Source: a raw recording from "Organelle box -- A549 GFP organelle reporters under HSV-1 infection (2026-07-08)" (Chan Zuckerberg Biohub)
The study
Live A549 human lung adenocarcinoma cells, each well carrying one GFP-tagged organelle marker, are left uninfected or given mCherry-tagged herpes simplex virus 1 (HSV-1) at MOI 3 and imaged on a spinning-disk confocal every 3 h.

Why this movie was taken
It is one of 21 infected fields (wells B5, C5) with this marker; 14 uninfected fields (wells A5, D5) are the control. It was not chosen for what it shows and may be uneventful. Top left: GFP-ATP1B3, a plasma membrane marker, as a maximum projection that may not span the cells' whole depth. Top right: label-free phase reconstructed from brightfield, one plane. Bottom left: the virus's mCherry, which fills infected cells, one plane. Bottom right: Hoechst (DNA), one plane. Seven frames, at 0, 3, 6, 9, 12, 15 and 18 h after virus was added; 0.351 µm per pixel. Cells can move, divide or detach unseen between frames. Fluorescence is shown at gamma 0.7 with fixed contrast, and the brightest parts can saturate. Bleaching, drift and focus are uncorrected. Fields of one well may overlap and are not independent replicates.

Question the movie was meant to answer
What, if anything, changes in the ATP1B3 signal, cell shape, nuclei and viral mCherry over 18 h after virus is added, and how does this compare with uninfected fields?

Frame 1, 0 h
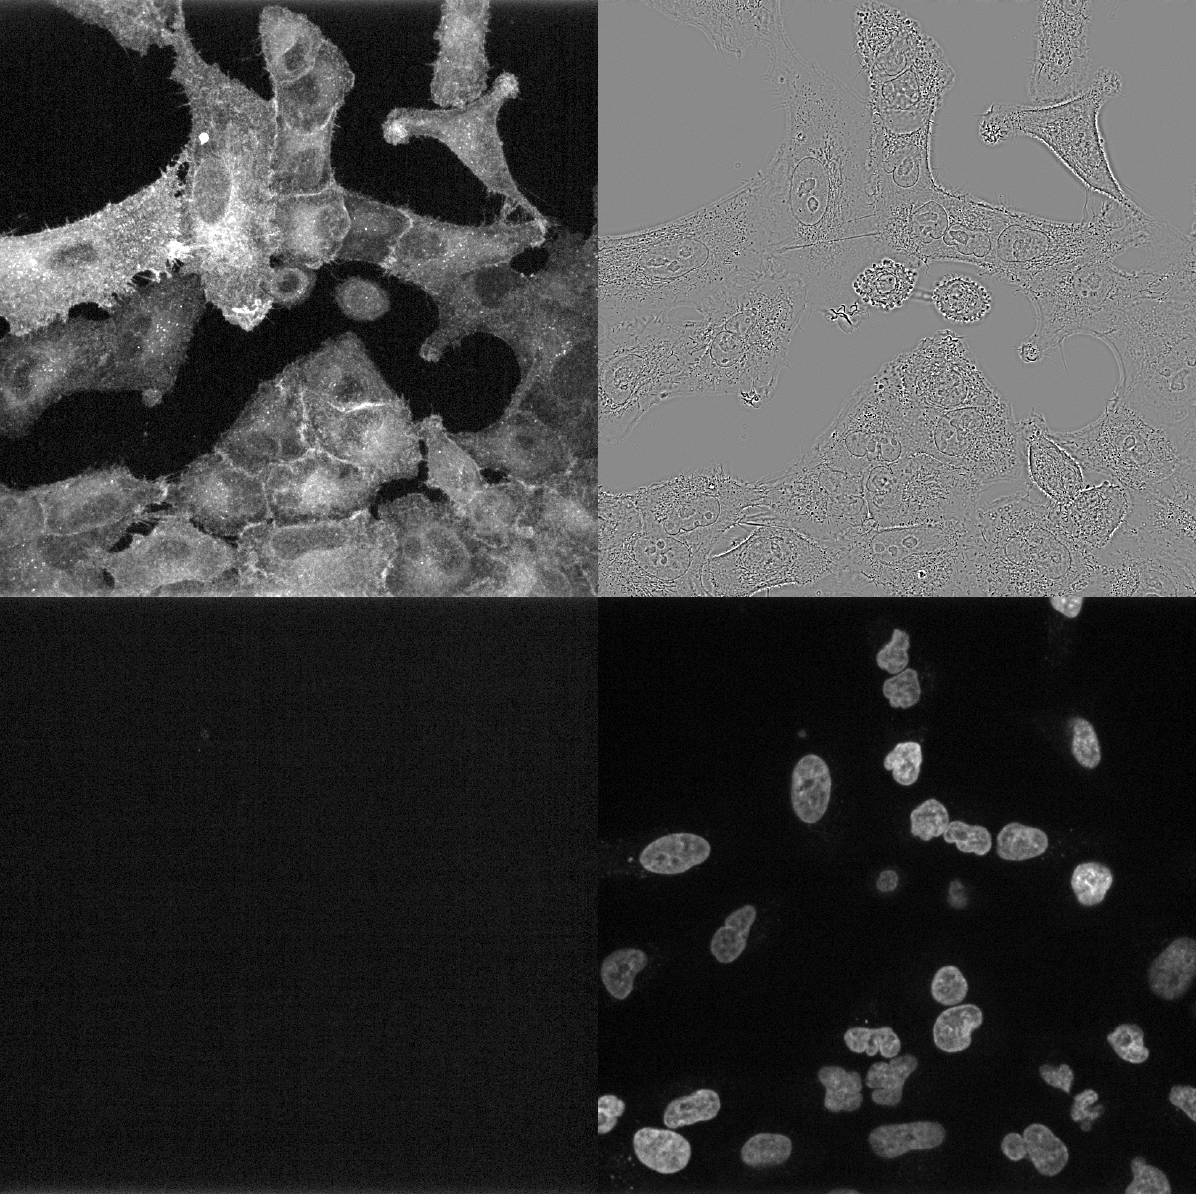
These A549 cells are epithelial-like lung cancer cells that attach, spread and form contacts with each other. GFP-ATP1B3 marks the β3 subunit of the Na⁺/K⁺-ATPase. In other work, β subunits help the catalytic α subunit fold and leave the ER for the plasma membrane, where the pump exports three Na⁺ and imports two K⁺ per ATP. The experiment asks whether HSV-1 disturbs this surface as it takes over the cell: its genome enters the nucleus, is transcribed and replicated there, and host protein synthesis is suppressed.

At 0 h no cell shows viral mCherry above background, as expected before viral genes have been expressed; virus may already be bound, but this could not be seen. Most cells are flat and well spread. ATP1B3 outlines their contacts and the fine protrusions on free edges, with further signal in puncta and around nuclei, probably pump in secretory or endocytic membranes plus overlying surface in the projection. Its level differs widely between neighbours, so each cell must be compared with itself. Nuclei have interphase chromatin texture and visible nucleoli; several are already lobed, so lobing alone cannot indicate infection. Two rounded cells with small nuclei, joined by a thin strand, may be recently divided daughters, though poorly attached cells are possible.

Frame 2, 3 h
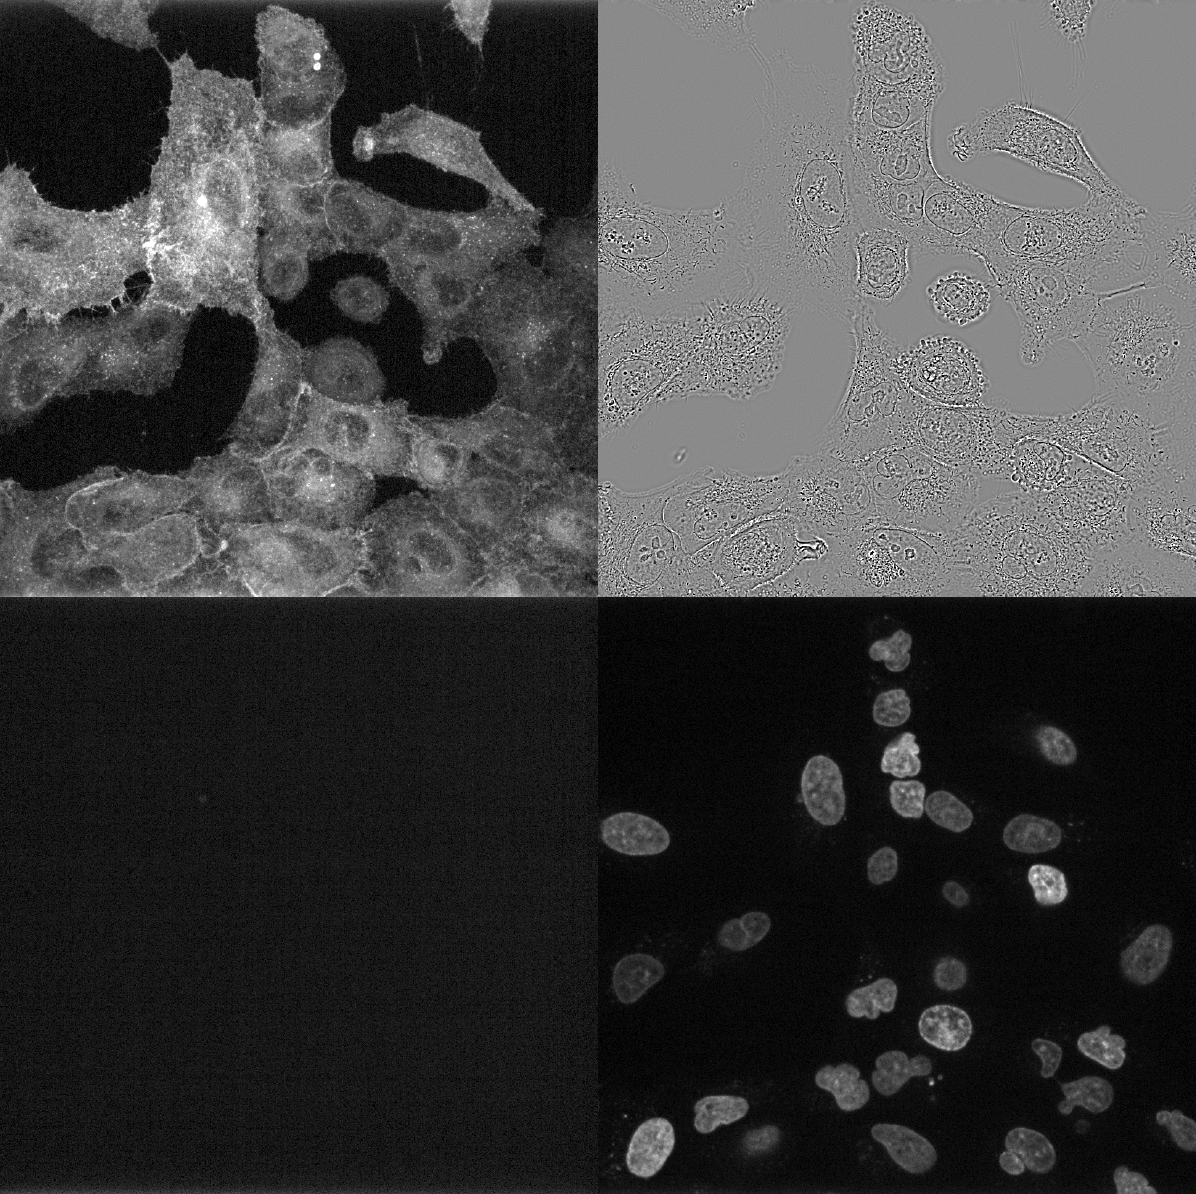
The cells are still moving and exchanging contacts, and no infected cell can be identified: viral mCherry remains at background. Entry and early viral transcription may be under way unseen, because the reporter must be expressed, mature and accumulate before it shows; the reporter's promoter is not given.

A cell from the lower cluster has extended across the gap to the strongly ATP1B3-positive cell, making a bridge, while a neighbour at the cluster's edge has become rounder. The three-armed cell at the upper right has withdrawn one arm, leaving thin strands that are probably retraction fibres. Uninfected A549 cells extend, retract and leave such fibres too, so this can be ordinary motility. Of the two rounded cells, one now lies against its neighbours with a larger nucleus, as a re-spreading daughter would, but the other remains round with a small nucleus, so recent division is still unproven.

ATP1B3 still marks contacts, free edges and puncta, including a long border beside the bridging cell. Its level over cells is about 20% lower than at 0 h, against 3 to 7% in four uninfected fields, too small a difference in one field to call viral. Nuclei keep interphase chromatin texture.

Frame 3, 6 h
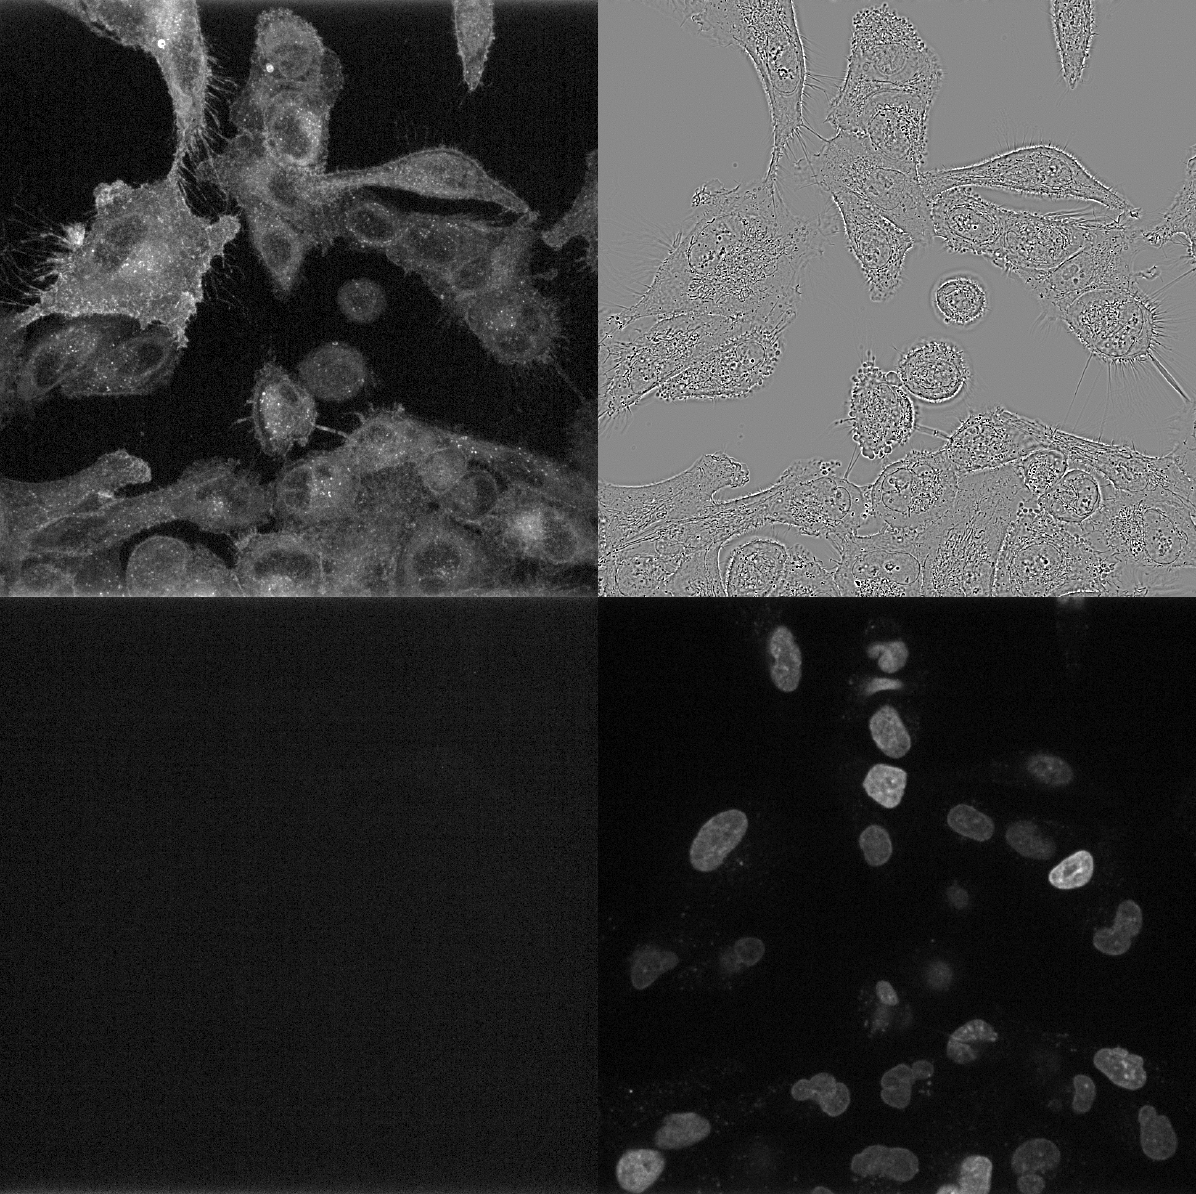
The cells are withdrawing from the central gap and swapping contacts as the first trace of viral gene expression appears: the elongated cell at the upper right, now a spindle, and the cell at the upper edge carry mCherry barely above background. Infection cannot yet be assigned to any other cell.

The bridging cell has lost its span: a compact, rough-edged cell in its place stays tethered to the lower cluster by a thin strand, beside the neighbour that rounded earlier. The strongly ATP1B3-positive pair has come apart, leaving one cell beside the gap and probably the other above it, with pump-bearing retraction fibres along their edges. The spindle cell has reached the upper column. Actomyosin contraction with weakened adhesion probably drives this. Single retractions could be ordinary motility, but cells here now cover slightly less area than at 0 h, whereas four uninfected fields spread and filled gaps over the same time, so an early viral effect is plausible.

In the lower cluster, ATP1B3 borders are fainter and puncta stand out more. ATP1B3 over cells has fallen to about half its 0 h level, against 82 to 87% in uninfected fields, so bleaching alone is unlikely; endocytosis, contact loss or reduced supply could contribute.

Of the two small rounded cells, one has spread into a tapered shape; the other is still round, which favours poor attachment over recent division for that cell.

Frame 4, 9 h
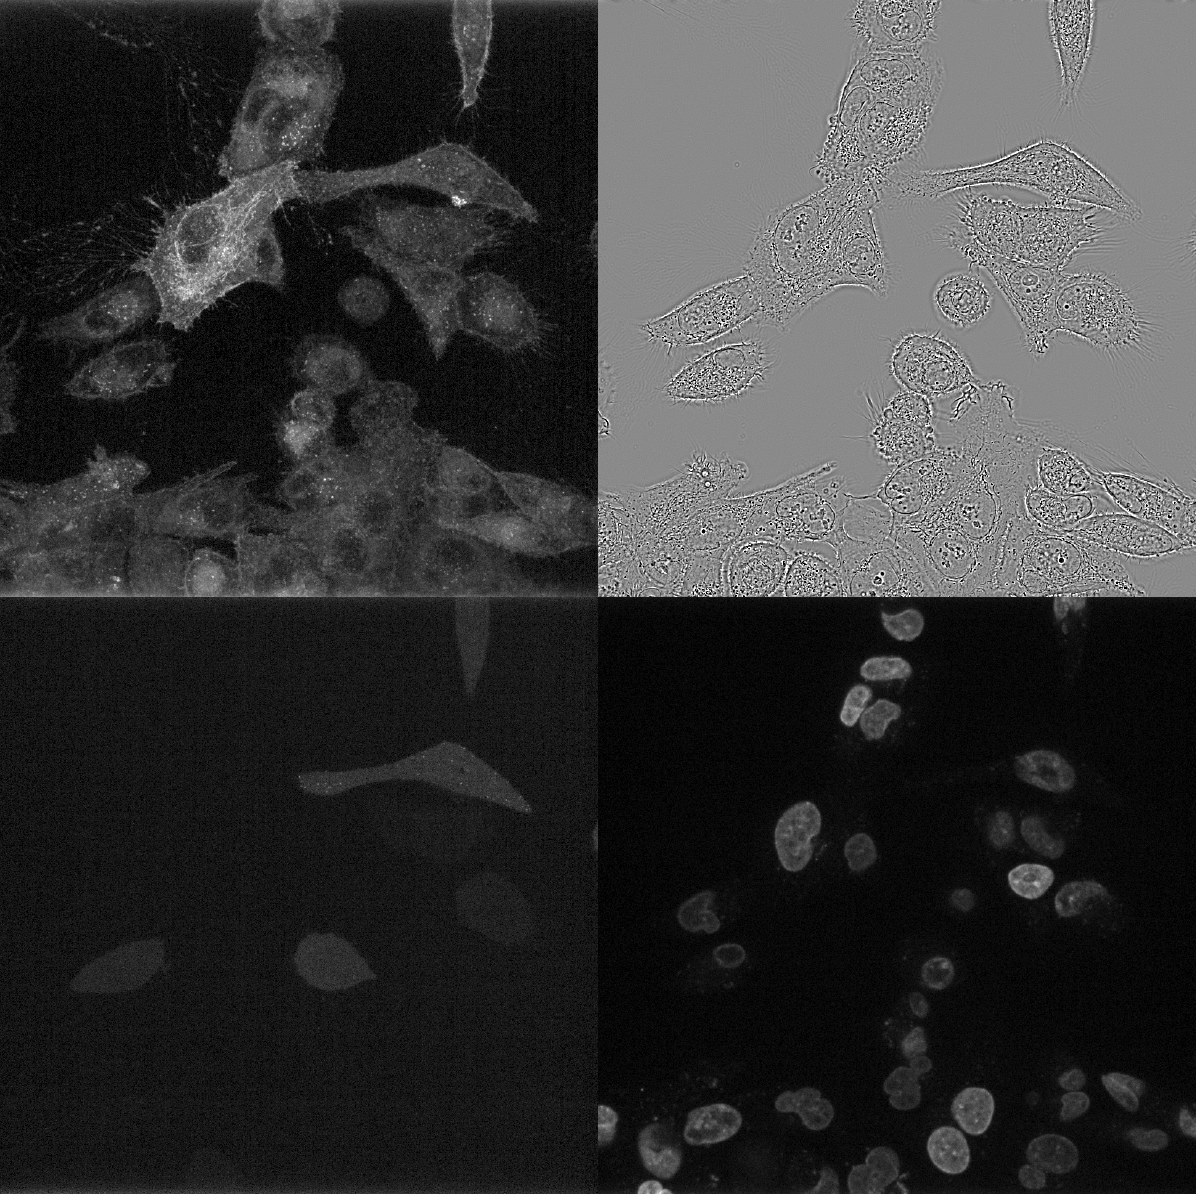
Viral gene expression has become obvious: mCherry now fills the spindle cell, the elongated cell at the upper edge, the lens-shaped cell on the left and the neighbour that rounded by 3 h, with a fainter signal in two cells of the right-hand cluster. Onset differs between cells, as in other work, where it varied by more than 3 h even at MOI 5 (PMC5671993); mCherry-negative cells may still be infected.

Shape does not yet separate the two groups. The spindle cell remains elongated, and the cell that had rounded has extended toward the lower cluster. The strongly ATP1B3-positive cell, still mCherry-negative, has crawled up to the re-spread tapered cell, leaving a fan of pump-bearing retraction fibres; its former partner is no longer in view. Cells have drawn back to about 54% of the field, from 69% at 0 h, while uninfected fields keep filling.

ATP1B3 still outlines mCherry-positive cells and marks puncta, so pump-bearing membrane persists, but its level over cells is about 40% of that at 0 h, against 81 to 87% in uninfected fields, in mCherry-negative cells too. Reduced synthesis could leave turnover and bleaching unreplaced. The lens-shaped cell's nucleus has a Hoechst-bright rim, but one lobe already had it at 6 h, before its mCherry appeared, so it is weak evidence for chromatin margination.

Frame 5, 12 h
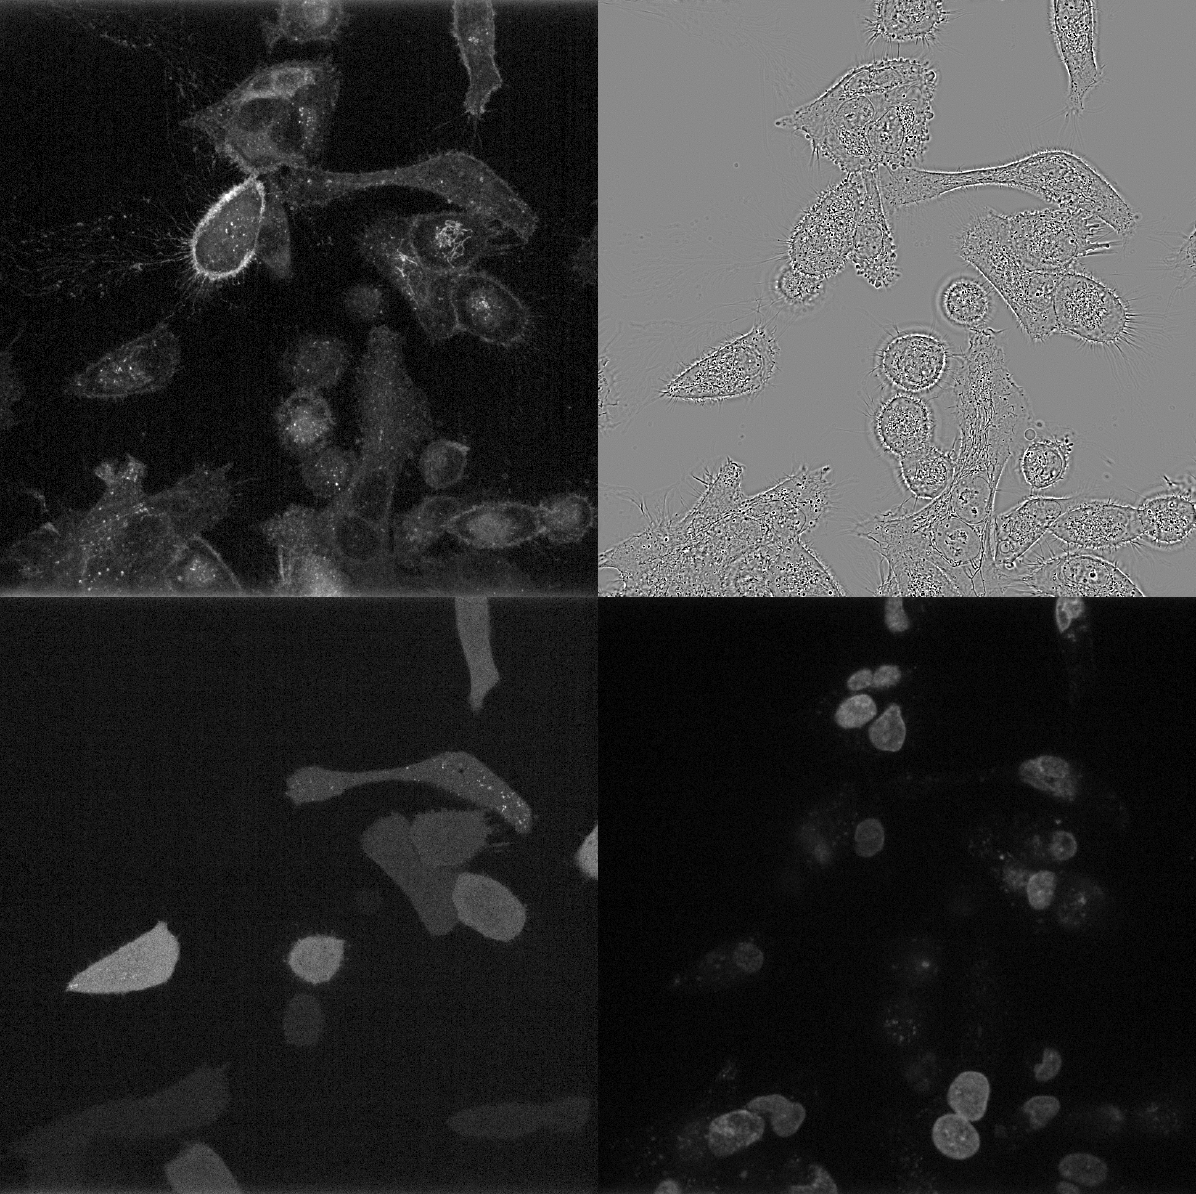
Infection is advancing and the layer is opening into separate cells. mCherry has risen strongly in the lens-shaped cell, about tenfold, and in the cell that rounded earlier, and now fills all three right-hand cluster cells and, faintly, several lower cells, as viral gene products accumulate and slower infections become detectable.

The mCherry-positive cell above the lower cluster has rounded again, and its neighbours have rounded or pulled apart. Cells cover about half the field, while uninfected fields are 84 to 99% covered, so the retraction belongs to the infected condition. Within the field it does not follow reporter level: the strongly ATP1B3-positive cell contracted to an oval without visible mCherry, while the mCherry-positive spindle cell stayed elongated. The oval's bright ATP1B3 rim probably reflects the same membrane gathered into steeper sides, rather than new pump.

Elsewhere ATP1B3 is about a quarter of its 0 h level, against 68 to 86% in uninfected fields. In two right-hand mCherry-positive cells it forms a tangle or cluster over the nucleus. This could be reorganised secretory or endocytic membrane, or dorsal surface folds in the projection. Several nuclei dim, probably because rounding lifts them from the Hoechst plane, though Hoechst also fades in uninfected fields. The lens-shaped cell's bright nuclear rim has given way to a mottled texture.

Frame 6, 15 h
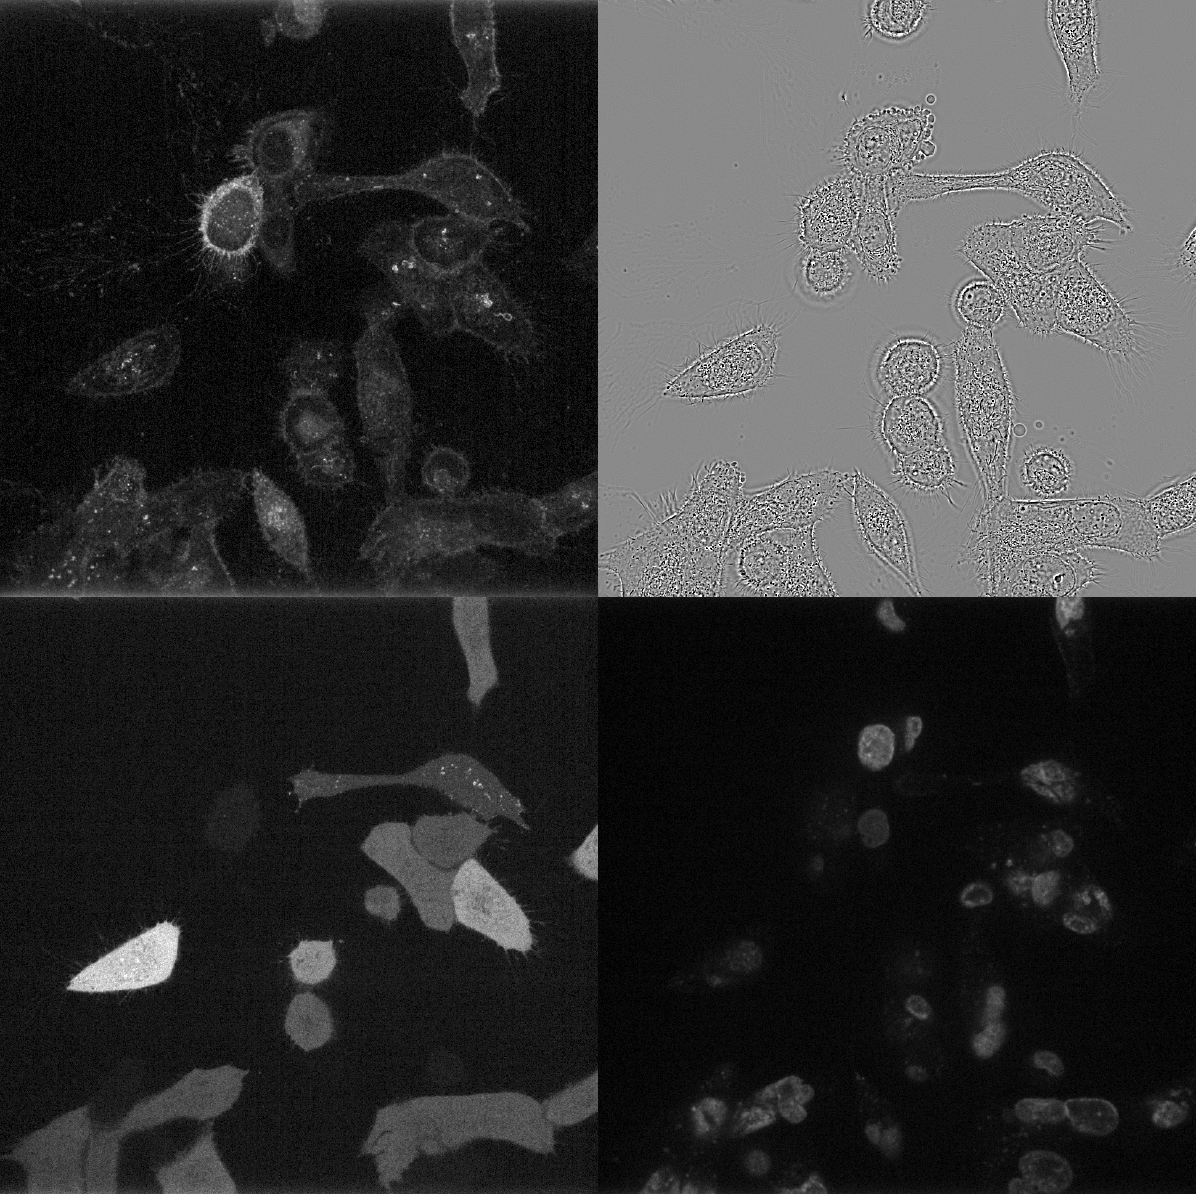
Viral gene expression is spreading and deepening. mCherry rises again in the lens-shaped cell and right-hand cluster, fills the small round cell beside that cluster, and is now faintly detectable in the strongly ATP1B3-positive cell, so that cell's earlier contraction may have preceded detectable reporter. The spindle cell's diffuse signal barely rises, suggesting slower expression; its mCherry puncta may be aggregates or lysosomes.

Cells change shape in both directions. Compact cells at the lower right have been replaced by a flat sheet, probably through re-spreading; its mCherry is even around two touching nuclei with no clear ATP1B3 border between them, so it may be a binucleate or fused cell. The mCherry-negative upper column has shrunk to two nuclei in focus, leaving bare ground and debris where at least one more cell stood, and its remaining edge bears bleb-like vesicles; cell loss is likely, though detachment itself was not seen.

In the brightest right-hand cell, Hoechst is patchy with bright clumps, and mCherry is uneven over the nucleus; a lower-right nucleus has a Hoechst-bright rim. Viral replication compartments displacing chromatin could do this, and nuclear texture is also coarser in another infected well but not in uninfected fields, so focus alone is a poor explanation. The neighbour's ATP1B3 tangle has largely resolved, while the brightest cell now has bright clumps and ring-like structures, perhaps endocytic membrane. Surface ATP1B3 persists, though many borders are faint.

